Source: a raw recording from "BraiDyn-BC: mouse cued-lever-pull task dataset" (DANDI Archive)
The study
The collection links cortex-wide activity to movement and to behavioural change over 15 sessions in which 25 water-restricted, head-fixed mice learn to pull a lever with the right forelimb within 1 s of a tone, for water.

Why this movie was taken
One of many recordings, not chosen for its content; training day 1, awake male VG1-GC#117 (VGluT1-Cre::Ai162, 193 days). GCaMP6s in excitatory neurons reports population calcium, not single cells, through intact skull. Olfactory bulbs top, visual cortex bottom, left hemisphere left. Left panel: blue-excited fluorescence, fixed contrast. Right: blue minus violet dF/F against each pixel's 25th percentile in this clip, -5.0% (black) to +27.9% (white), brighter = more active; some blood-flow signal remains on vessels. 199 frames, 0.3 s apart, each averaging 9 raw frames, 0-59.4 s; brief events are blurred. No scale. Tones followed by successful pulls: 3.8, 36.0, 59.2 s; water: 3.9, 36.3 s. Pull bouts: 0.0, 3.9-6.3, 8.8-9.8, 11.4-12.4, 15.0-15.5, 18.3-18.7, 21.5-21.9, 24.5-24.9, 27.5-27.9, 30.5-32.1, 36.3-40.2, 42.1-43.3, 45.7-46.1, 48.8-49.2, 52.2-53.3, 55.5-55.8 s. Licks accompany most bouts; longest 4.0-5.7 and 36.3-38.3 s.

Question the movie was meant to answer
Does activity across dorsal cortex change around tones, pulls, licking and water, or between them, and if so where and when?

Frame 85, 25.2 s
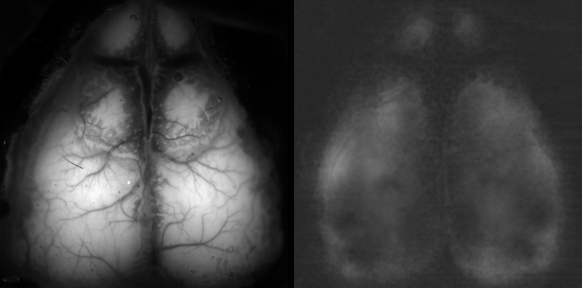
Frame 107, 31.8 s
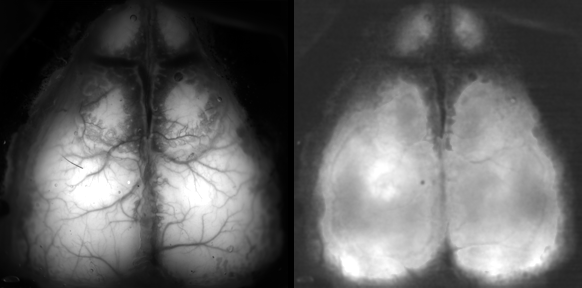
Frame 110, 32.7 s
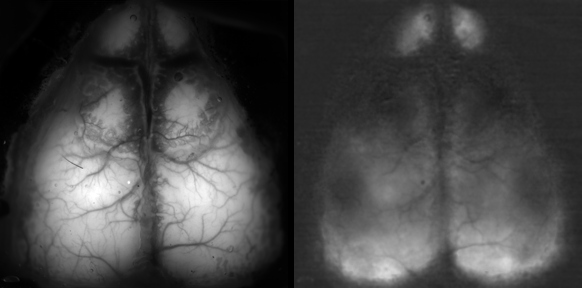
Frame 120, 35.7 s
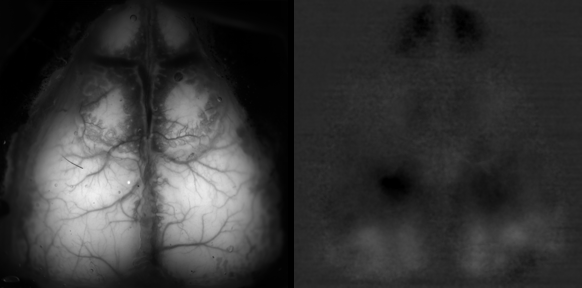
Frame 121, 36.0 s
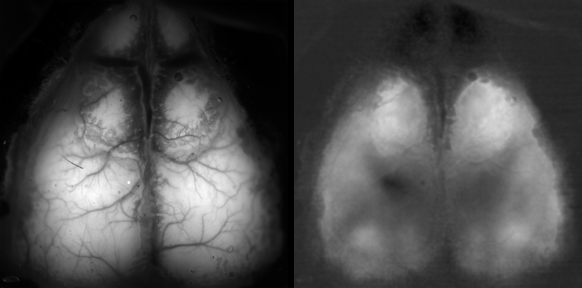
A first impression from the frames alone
A pre-pull-like cortical pattern at 33.9 s, about when the next pull of the rhythm was due, with no pull. At 30.3 s, just before the 30.5 s pull, the frames show two frontal patches, active lateral bands and dark paired limb-trunk spots. A similar map returns at 33.9 s (frontal and lateral about 6-8%, limb-trunk spots dimmer than their surround) with no recorded pull or lick. Listed pull onsets are mostly 3.0-3.6 s apart, so a pull after the 30.5 s onset was due at roughly 33.5-34.1 s. A weaker relative appears at 57.6-57.9 s, again without a pull. Inference: this may be a withheld or aborted self-paced pull, with cortex running the initiation pattern without full recruitment or limb feedback. Spontaneous facial movement or ordinary network activity is an equally live alternative, and one omitted beat is weak evidence.

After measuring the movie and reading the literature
Brief frontal cortex flash without a lever pull
For about half a second, front and side parts of a mouse's cortex lit up with no lever pull, but similar patterns appear in mice that barely pull, so this single event does not show a planned pull being held back.

Not testable here: whether the animal was preparing a pull, since lever trace, muscle and face recordings were unavailable. One omitted beat cannot test a rhythm.

While this mouse pulled a lever about every three seconds, one interval passed without a pull, and midway the frontal motor patches and lateral somatosensory bands flashed for about half a second. That is real. Frontal signal rose 10.0 points and lateral 6.5, while the limb-trunk spots did not rise. The uncorrected blue channel shows it, without image shift or saturation, so the violet subtraction did not create it. Averaging nine raw frames blurs its timing, the display floor hides how dark the comparison map at 30.3 s was, and one minute of one session gives few intervals. No threshold pull occurred: it would have delayed the tone.

The reading is weaker. The resemblance to 30.3 s is r=0.55, and that earlier map is not typical: it preceded 1 of 11 independent self-paced pulls. The 33.9 s map is not significantly enriched before pulls in any of this mouse's three clips, yet is enriched at pull onset in all three. It resembles the opening of a pull without the limb rise seen in all 15 measured pulls.

Animals that hardly pull show similar maps. Matches fill 5.5% of a no-pull movie and 27.0% of a one-pull movie, against 6.5% here without the event. A stricter event, frontal and lateral rising with limb cortex flat, occurs 8 times among 62 frontal rises: 2 here, 6 in three of five other movies, none in two. In this mouse the four strict events follow the previous pull by 3.4, 2.4, 8.8 and 5.2 s, so one is on the beat.

Some results cut the other way. On day 12 matches do concentrate before pulls (13.9 vs 4.3%). Strict events are uncommon. Stillness does not explain the map everywhere: it falls with body load in three of six movies, not in this one. Other mice are only roughly aligned.

I infer spontaneous frontal-lateral activity, possibly with a small facial movement. A withheld pull keeps about 10%. The source text I read covers pull-aligned activity only. The nearest paper, PMC10592480, already describes symmetric frontal fluctuations at rest without discernible output; what remains new is one instance in a lever task.

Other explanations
1. Withheld or aborted self-paced pull (the reader's idea), ~10%. FOR: onset-like map; 3.4 s after the previous onset; no limb rise; day-12 concentration before pulls. AGAINST: no pre-pull enrichment in this clip; similar patterns in mice that barely pull; the four strict events in this mouse come 3.4, 2.4, 8.8 and 5.2 s after the previous onset, so only 1 of 4 is on the beat. The preceding bout lasted 30.5-32.1 s, so the due time depends on counting from onset or release.
2. Lever deflection under the 1 mm threshold, ~7%. FOR: only >1 mm is logged as a pull. AGAINST: no limb-trunk rise; body load 0.7 for 32-34 s and 0.1 for 34-36 s (caption). Untested without the lever trace.
3. Small whisk or jaw movement: inside the best explanation. The lateral bands sit about where facial somatosensory cortex lies (inference). Untested.
4. Tone anticipation, ~5%. FOR: of 8 strict events, 3 lie 0.9 s from a tone, 1 on a tone. AGAINST: 33.9 s is 2.1 s before its tone, and tones are frequent in those movies.
5. Artefact, <3%.

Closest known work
Nearest: PMC10592480 (Shahsavarani et al. 2023, opened). Same: awake mice, wide-field; bilaterally symmetric anterior-lateral frontal fluctuations at rest, less synchronised with posterior cortex, random in phase, not tied to discernible input or output. Differs: treadmill, no task, jRGECO1a; a frontal map with lateral bands was not shown to match. What is left as new is one instance inside a lever-pull task.
PMC9671502 (eLife 2022, opened). Same: self-initiated lever pulls, wide-field, 3 s lockout giving inter-pull peaks near 3 s, oscillations attributed to repetitive recent pulls, body movement falling before pulls. Differs: no withheld-pull event in the passages read.
PMC8186564 (Neuron 2021, opened). Same: secondary and primary motor cortex recruited without overt movement. Differs: driven by visual evidence.
PMC12871110 (preprint, opened): cortical motifs before spontaneous forepaw movements; no withheld movement.
PMC12307678 (source, opened): pull-aligned maps only.

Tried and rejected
Tests the claim needs that could not be run: lever trace below 1 mm, EMG, face video, full session at 30 Hz. Tests run that went against it: pre-pull enrichment, rhythm of strict events, absence in non-pulling mice. Mean pre-pull template: pairwise r from -0.71 to 0.77, too variable to use alone. The shift test found no pre-pull enrichment but did detect onset enrichment in all three clips, so it can find a case. Body-load test printed only in a check after truncation in a check. The match fraction in this clip was first counted with the event matching itself (8.5%); corrected to 6.5%. Another version of my draft gave episode rates per clip instead of per pull-free minute; corrected. Day 13 at 35.1 s was dropped as an example because a larger rise with limb activity (14.8 points) followed at 35.4 s.

